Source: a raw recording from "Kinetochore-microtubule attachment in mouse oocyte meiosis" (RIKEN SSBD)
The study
The authors image mouse oocytes in meiosis and ask how the stability of attachments between kinetochores and microtubules is regulated in space and time during meiosis I.

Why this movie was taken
It is one of several similar recordings of oocytes expressing two kinetochore markers; the folder name says the first 5 h of meiosis I. The stage at the first frame is not recorded. No drug or other treatment is stated; the meaning of "Nuf" in the file name is not explained. Left panel: fluorescence, maximum projection of 17 planes 1.5 µm apart; green is Hec1-mEGFP (outer kinetochore), magenta is tdTomato-CENP-C (inner kinetochore). Right panel: transmitted light, middle plane only. 13 frames, about 19.5 min apart, 0 to 233.7 min from the first frame; 3 are missing and black. 0.060 µm per pixel, 27 µm field. Projection hides depth. Images are smoothed, gamma 0.8, with one fixed contrast per channel for this movie, so a weak channel can show mostly background; bleaching is uncorrected. Whole-field jumps are probably microscope re-centring.

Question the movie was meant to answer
The record states none for this file; a neutral one is, where are the outer and inner kinetochore markers, and how do their signals, positions and spacing change over these hours?

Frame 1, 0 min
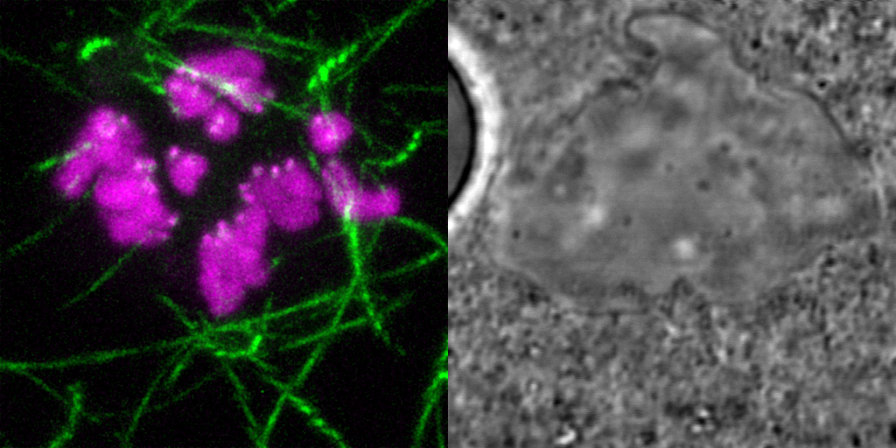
A mouse oocyte in meiosis I has to separate paired homologous chromosomes (bivalents) using a spindle built without centrioles. On each bivalent, CENP-C anchors the inner kinetochore to centromeric chromatin, and Hec1, part of the Ndc80 complex, grips microtubules at the outer face. In mouse oocytes generally, microtubules first form a ball and then a bipolar spindle, and attachments stabilise gradually over hours. The movie can follow where both layers sit as this happens, though it shows attachment stability only indirectly.

This oocyte has probably just passed nuclear envelope breakdown. The granule-free nuclear area survives, about 23 µm across, but its outline is creased and lobed, and a weak Hec1 haze fills it above the level of the cytoplasm, whereas in a sister oocyte with an intact nucleus the nuclear interior is dark for Hec1. Condensed chromosomes lie in scattered clumps around a mostly empty centre, with no plate. tdTomato-CENP-C coats whole chromosomes as well as brighter dots at their edges, probably because excess protein binds chromatin. Faint Hec1 coincides with many dots, so outer kinetochores seem to be at least partly loaded.

Most Hec1 instead decorates long filaments, largely around the nuclear area. These could be cytoplasmic microtubule bundles bound by excess Hec1 or polymers of the expressed protein itself; microtubules are not labelled independently, so neither the filaments nor their absence maps the spindle. Filaments crossing chromosomes may only overlap in projection, so they do not demonstrate attachment.

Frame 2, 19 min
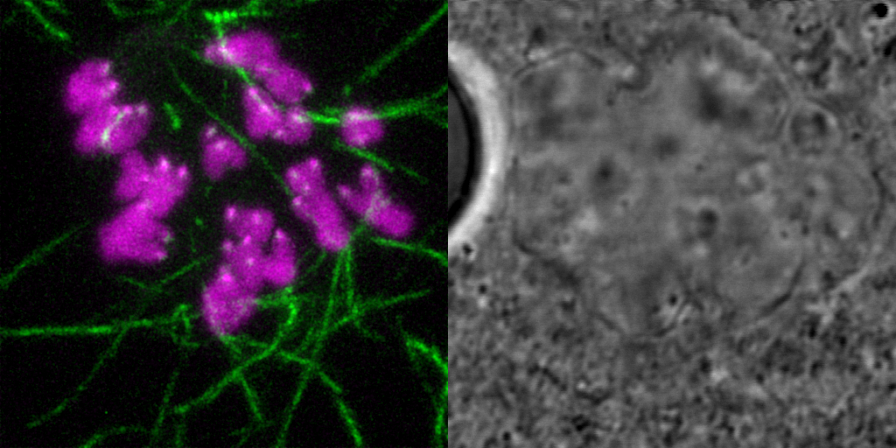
The chromosomes are resolving into more distinct units, with no ordered arrangement yet. The clump beside the empty centre has divided into an elongated body and a knobbly cluster, and gaps are clearer elsewhere. Ongoing condensation probably contributes, although rotation in projection could also open gaps. CENP-C dots stand out better at chromosome tips, many facing the centre. Mouse centromeres lie near chromosome ends and cluster at the nucleolus before meiosis resumes, so this arrangement may be a remnant of that organisation. Early microtubules, which this movie does not label, could also contribute.

Hec1 at the clearest dots looks somewhat stronger than at the start, perhaps 1.5- to 2-fold, so outer kinetochores may still be loading; the initial clumps make starting dots hard to isolate, so this is tentative. Filaments remain much brighter. A long filament now crosses the central space and short pieces lie among the chromosomes; they may have entered through an opened envelope, or lie above or below. The granule-free area has changed shape yet keeps its lobed boundary, so granules are still largely excluded. No attachment can be judged.

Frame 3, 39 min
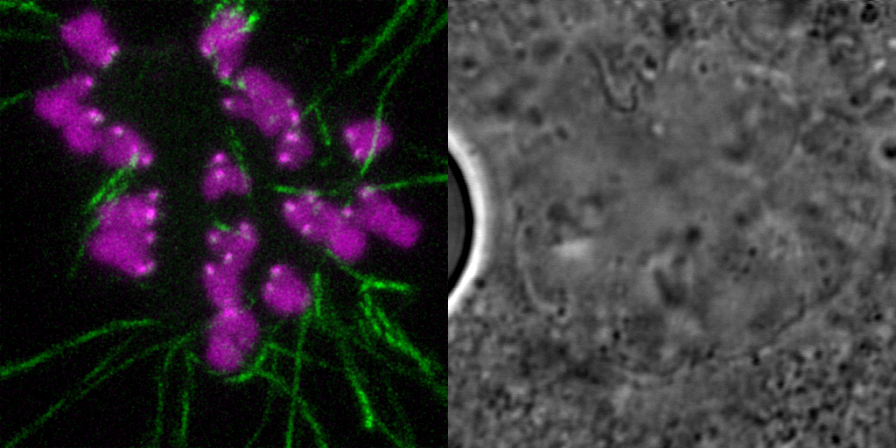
The bivalents are individualising further. The lower cluster has loosened into more distinct bodies, and CENP-C dots stand out more sharply against dimmer chromosome arms. The arm signal has fallen by about a third since the start while the dots have, if anything, brightened, so bleaching alone cannot explain the change. More likely the excess CENP-C is leaving the arms, perhaps partly to centromeres, while condensation compacts the dots. One large clump lines up several dots along its centre-facing edge, as inherited centromere clustering or early microtubule contacts could both produce, though it may contain more than one bivalent.

Hec1 at these dots has not visibly changed over this interval. The long filament crossing the centre is gone: it may have disassembled or moved, or lain outside the nuclear area. Most filaments now fan outward from its margin, with only short ones between chromosomes. Granules remain largely excluded and a sharp membrane-like fold persists, so envelope remnants may still keep organelles and filaments out. No congression is visible; spindle microtubules, being unlabelled, could already be forming unseen.

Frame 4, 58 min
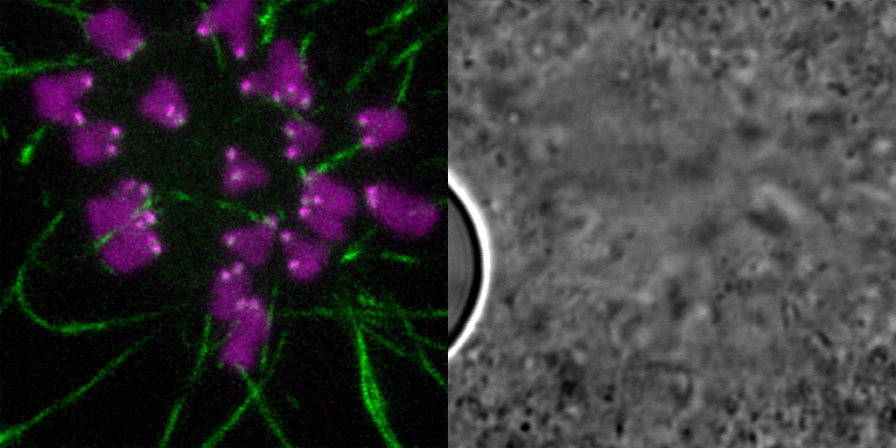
The bivalents have become compact, separate units, many now heart-shaped or triangular with two CENP-C dots on one side. The pair probably marks the two homologues, each dot a closely joined sister-kinetochore pair. In several, the dots sit only about 1-1.5 µm apart and face the centre with the arms trailing outward, so these bivalents are not stretched between opposite poles. The large clump now shows about six dots, confirming that it holds more than one bivalent. A chromosome also occupies the formerly empty upper centre, perhaps moved inward or rotated into view.

The nuclear boundary is dispersing: the sharp fold and lobed outline are gone and the margin blends into granular cytoplasm, though a focus shift could contribute. A broken Hec1 line now spans the centre between kinetochore-bearing edges, and another ends beside a bivalent, but projection leaves contact uncertain. Hec1 at the dots is unchanged, and there is no plate. In mouse oocytes generally, microtubules are nucleated as the envelope breaks down (PMC7253481), so a ball of unlabelled microtubules could already occupy the seemingly empty centre.

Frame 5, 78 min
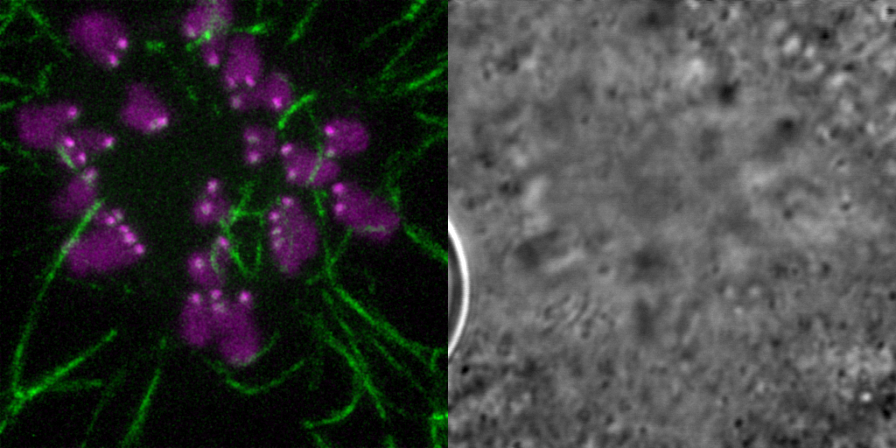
The separated bivalents hold a ring-like arrangement around a nearly filament-free centre, most still with their kinetochores facing inward. In mouse oocytes generally, an apolar spherical spindle forms first and chromosomes move along its surface to its rim (PMC12457643). An unlabelled microtubule ball inside this ring would fit, with kinetochores turned toward it; the inward orientation could equally persist from the nucleus. The movie cannot separate these. Paired dots remain close, so there is no sign of sustained bipolar stretching.

Hec1 filaments have been rearranged within 20 minutes. They form a small branched web between the lower central bivalents, passing close to several CENP-C dots, and another ends beside the left-hand clump, while the line that crossed the centre has gone. Changes in depth or overlap could mimic some of this, and nearness in projection is not attachment. A weak, even Hec1 haze fills the chromosome-bearing region, several times above the surrounding cytoplasm; it may be soluble Hec1 in organelle-poor cytoplasm or Hec1 weakly bound to microtubules. Hec1 at the dots remains modest. The central cytoplasm is still granule-poor but has no distinct boundary, supporting envelope dispersal over a focus shift.

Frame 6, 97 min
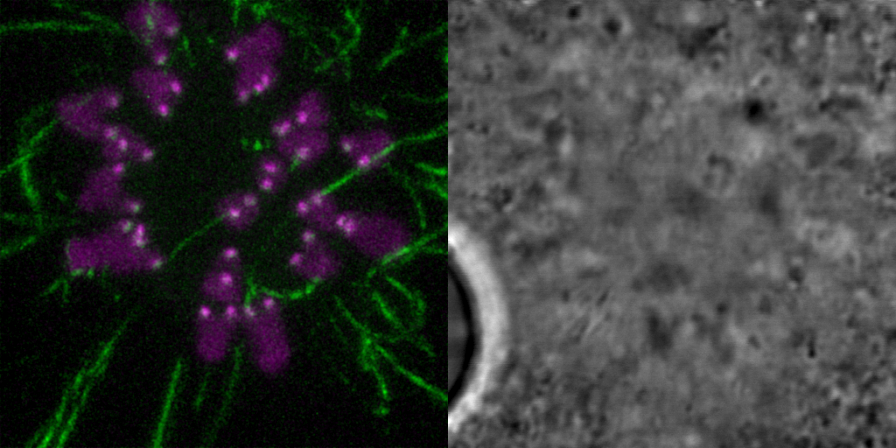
The bivalents continue to separate from one another but remain unstretched. The lower pair, previously touching, now stands as two bodies, each with two CENP-C dots about 1.3-1.5 µm apart. The many-dotted cluster to their right also seems to have resolved into two units, though rotation could help. About 40 CENP-C dots can now be counted, as expected for 20 bivalents with one fused sister-kinetochore pair per homologue.

Most bivalents form a rosette, kinetochores inward and arms outward, still nearly as wide as the former nucleus. Two dots on one right-hand bivalent appear closer, about 1.2 to 0.5 µm, through tilting or relaxation; no bipolar stretching is evident.

The Hec1 web has gone. A curved filament now passes between lower bivalents, a thin one reaches the central bivalent, and another ends beside a right-hand kinetochore. The filaments are therefore mobile or turning over, but whether they are microtubules, and whether they touch kinetochores, cannot be told here. Hec1 at kinetochores remains modest.

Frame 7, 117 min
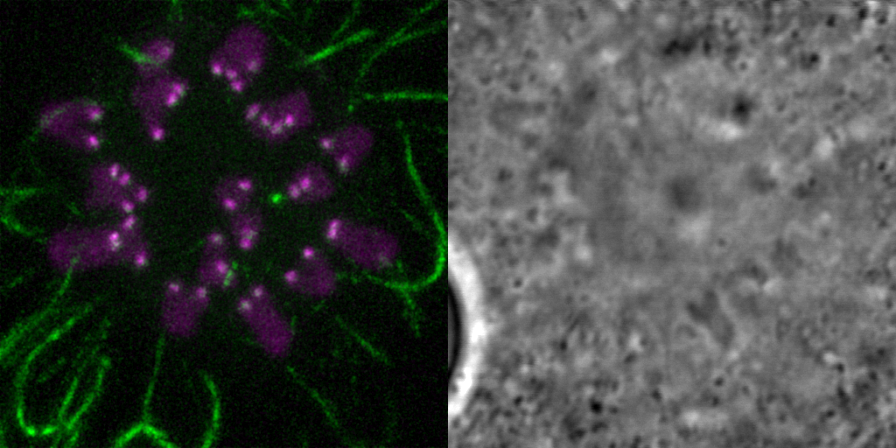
The bivalents remain in a rosette around a nearly filament-free centre, with no spindle fibres visible in transmitted light. Their outlines are more cleanly separated, and the rosette is perhaps slightly shorter along one axis (about 22 to 20 µm), but rotation could account for that. Most kinetochores still face inward. The close CENP-C pair on the right-hand bivalent stays about 0.5 µm apart and its neighbour's about 1.5-1.7 µm, so bipolar tension is still not apparent. The faint Hec1 haze over the rosette is nearly round, about 20 by 19 µm, as a still apolar microtubule ball or simply organelle-poor cytoplasm would give.

The Hec1 filament that ended beside a right-hand kinetochore has vanished, and the curved one between lower bivalents is reduced to a short fragment, so any contacts were brief. A compact Hec1 spot without CENP-C now lies among the bivalents, perhaps an end-on filament, a remnant or an aggregate.

Outside the rosette, filaments form long arcs and hooks, suggesting flexible bundles bent by cytoplasmic forces. Without a tubulin marker, Hec1-rich polymers of another kind remain possible. Hec1 at kinetochores shows no clear gain.

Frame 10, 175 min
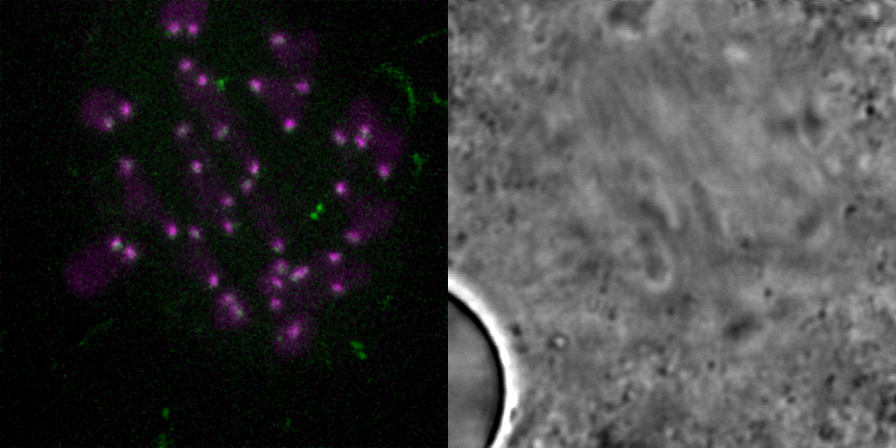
The oocyte has built an elongated fibrous spindle, and some bivalents are now stretched along it. Fine transmitted-light streaks run diagonally through the former chromosome-free centre, and several drawn-out bivalents lie parallel to them. CENP-C dots at the ends of the clearest ones are about 3-5 µm apart, versus mostly 0.5-1.7 µm in the pairs measured earlier. This fits homologues being pulled toward opposite poles, although individual bivalents cannot be traced across the missing frames. Capture is uneven: several peripheral bivalents remain compact, with dots about 1-1.4 µm apart facing inward, and there is no tight metaphase plate. In mouse oocytes, bivalents in the inner spindle generally stretch earlier than outer ones (PMC12457643).

The long Hec1 filaments have mostly broken down to fragments and spots, their visible length falling about sixfold across the gap, while Hec1 persists at kinetochores without an obvious gain, so bleaching alone is unlikely. The spindle region keeps only a diffuse Hec1 haze, a few times above the cytoplasm but now elongated to roughly 24 by 16 µm. The spindle fibres carry no coat like the filaments, so either only a special set of microtubules was decorated or the filaments were Hec1-rich polymers.

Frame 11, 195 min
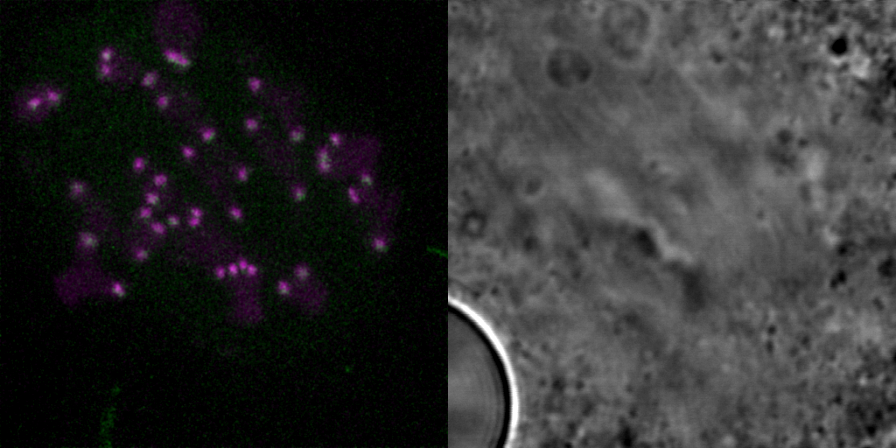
The spindle persists and still stretches a subset of bivalents, but it has not gathered them into a plate. Transmitted-light fibres again run diagonally through the chromosome region. Several faint, drawn-out bivalents lie roughly along them, with likely CENP-C partners about 3-4 µm apart, so pulling toward opposite poles appears sustained. Crowding makes pairings uncertain, and dots have rearranged too much to trace bivalents individually.

Peripheral bivalents lag. Several remain compact, with pairs about 0.8-1.4 µm apart, often facing inward with arms trailing outward. Probably they lack stable bipolar attachment. One lower body has four dots in a row over about 2 µm. About 40 dots are present in all, the number expected if each homologue shows one fused sister pair, so this is most likely two overlapping bivalents, not one with resolved sister kinetochores.

The Hec1 spots among the bivalents have gone, leaving a faint strand and a sliver farther out, while kinetochores retain Hec1 without an obvious gain. This is consistent with continued loss of the filaments, though some may have left the imaged volume. Spindle fibres still lack a comparable Hec1 coat; only the diffuse haze, elongated along the spindle, marks them out from the cytoplasm.

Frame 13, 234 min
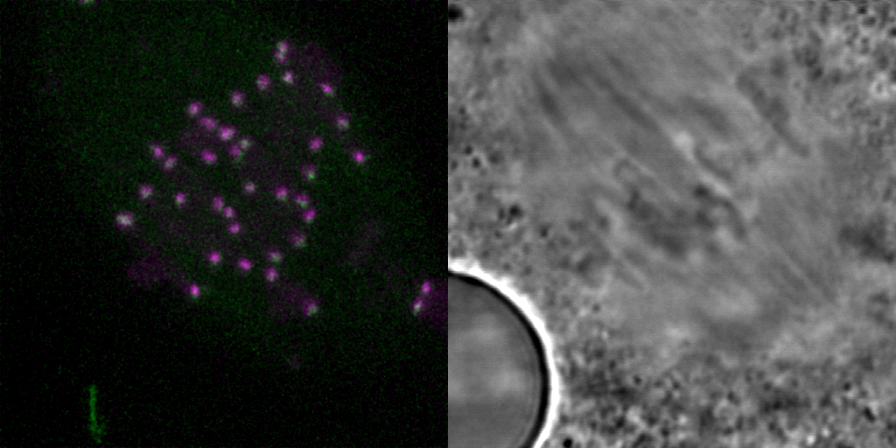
The spindle has now gathered most bivalents into a loose belt across its middle. In transmitted light the fibres are longer and straighter, over 20 µm end to end. The CENP-C dots of the belt spread about 13-14 µm along this axis, most of them within 8-9 µm, whereas at 195 min all dots spread over about 18-21 µm. Kinetochores line both ragged edges of the belt, probably homologues pulled toward opposite poles, but many lie between, so two clean rows are not resolved. Faint arms still lie within the belt, so this looks like bivalents that are mostly bioriented before anaphase, not separation, though pairings remain uncertain.

Far fewer peripheral bivalents lag. One compact bivalent lies beyond the belt toward one spindle end, its dots about 1.2 µm apart, so it probably lacks stable bipolar attachment. Another kinetochore spot, cut off by the field edge toward the opposite end, suggests a second straggler. The plate is still not tight, and the missing frame hides how quickly the others joined.

Kinetochores keep Hec1 without an obvious gain, while only one short Hec1 rod remains, outside the spindle. A diffuse Hec1 haze now outlines the spindle region, roughly 26 by 15 µm. Biorientation does not visibly require more Hec1 at kinetochores, although bleaching could mask a modest increase.

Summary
A mouse oocyte in meiosis I must turn scattered bivalents into pairs of homologues held between opposite spindle poles. CENP-C marks the inner kinetochore, on which outer Hec1 provides microtubule-binding sites. At 0 min, probably just after envelope breakdown, condensed chromosomes lay in clumps within a lobed nuclear area and faint Hec1 was already at many CENP-C dots. By 39-58 min they had resolved into compact bivalents and the nuclear boundary was dispersing. From 78 to 117 min the bivalents formed a rosette, most kinetochores facing inward, without clear stretching or visible spindle fibres; unlabelled microtubules could already have filled its centre.

By 175 min, after two missing frames, an elongated fibrous spindle was present and some bivalents were drawn out along it while peripheral ones stayed compact. This uneven stretching persisted at 195 min. By 234 min most bivalents formed a loose belt across a longer spindle, probably mostly bioriented, with one compact bivalent left outside and probably a second at the field edge. No anaphase was seen. Long Hec1 filaments declined slowly through 117 min and were mostly gone by 175 min, leaving a diffuse haze that elongated with the spindle.

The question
Partly answered. CENP-C first coats whole chromosomes with brighter dots at their edges (0 min), then stands out mainly as dots as arm signal falls about ninefold while dot signal stays within about a third of its peak, so bleaching alone cannot explain the shift. Hec1 overlaps many dots throughout. It may rise over the first 20 min, then shows no obvious gain; it is initially brightest on filaments (0-117 min). Kinetochores, about 40 dots as expected for 20 bivalents, move from clumps to an inward-facing rosette (97-117 min), then onto the spindle (175-195 min) and into a belt whose spread along the spindle narrows from about 18-21 to 13-14 µm (234 min). Likely homologous spacing rises from mostly 0.5-1.7 µm to about 3-5 µm in stretched bivalents at 175 min. Projection, uncertain pairing, bleaching and missing frames limit this; Hec1-to-CENP-C distance within kinetochores and attachment stability are not resolved.

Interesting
1. Hec1 filaments disappear as kinetochores retain Hec1 (0-117 versus 175-234 min), and spindle fibres show only a haze. Excess Hec1 may bind a temporary subset of microtubules or form its own polymers. In a sister oocyte the filaments already surround an intact nucleus and some persist beside a belt-stage spindle, so their loss is not a precondition for one. The loss is clear within the imaged volume; identity is uncertain. Tubulin co-labelling, brief nocodazole or cold treatment, lower expression and endogenous Hec1 staining would help.

2. Bivalents stretch at different times: compact peripheral ones coexist with elongated ones (175-195 min), and at least one lies outside the belt at 234 min. Other work in mouse oocytes found that inner bivalents stretch earlier than outer ones (PMC12457643), which fits. I am fairly confident of the difference, but not its cause. Faster 3D tracking with cold-stable microtubule and Mad2 assays could test it.

3. Kinetochores face inward from early clumps to the rosette (39-117 min). Inherited nucleolar clustering may set this orientation, or the early microtubule ball known in mouse oocytes, unlabelled here, may maintain it. The orientation is fairly certain; its origin is a guess. Imaging from before envelope breakdown with tubulin labelling, with and without nocodazole, could separate these.

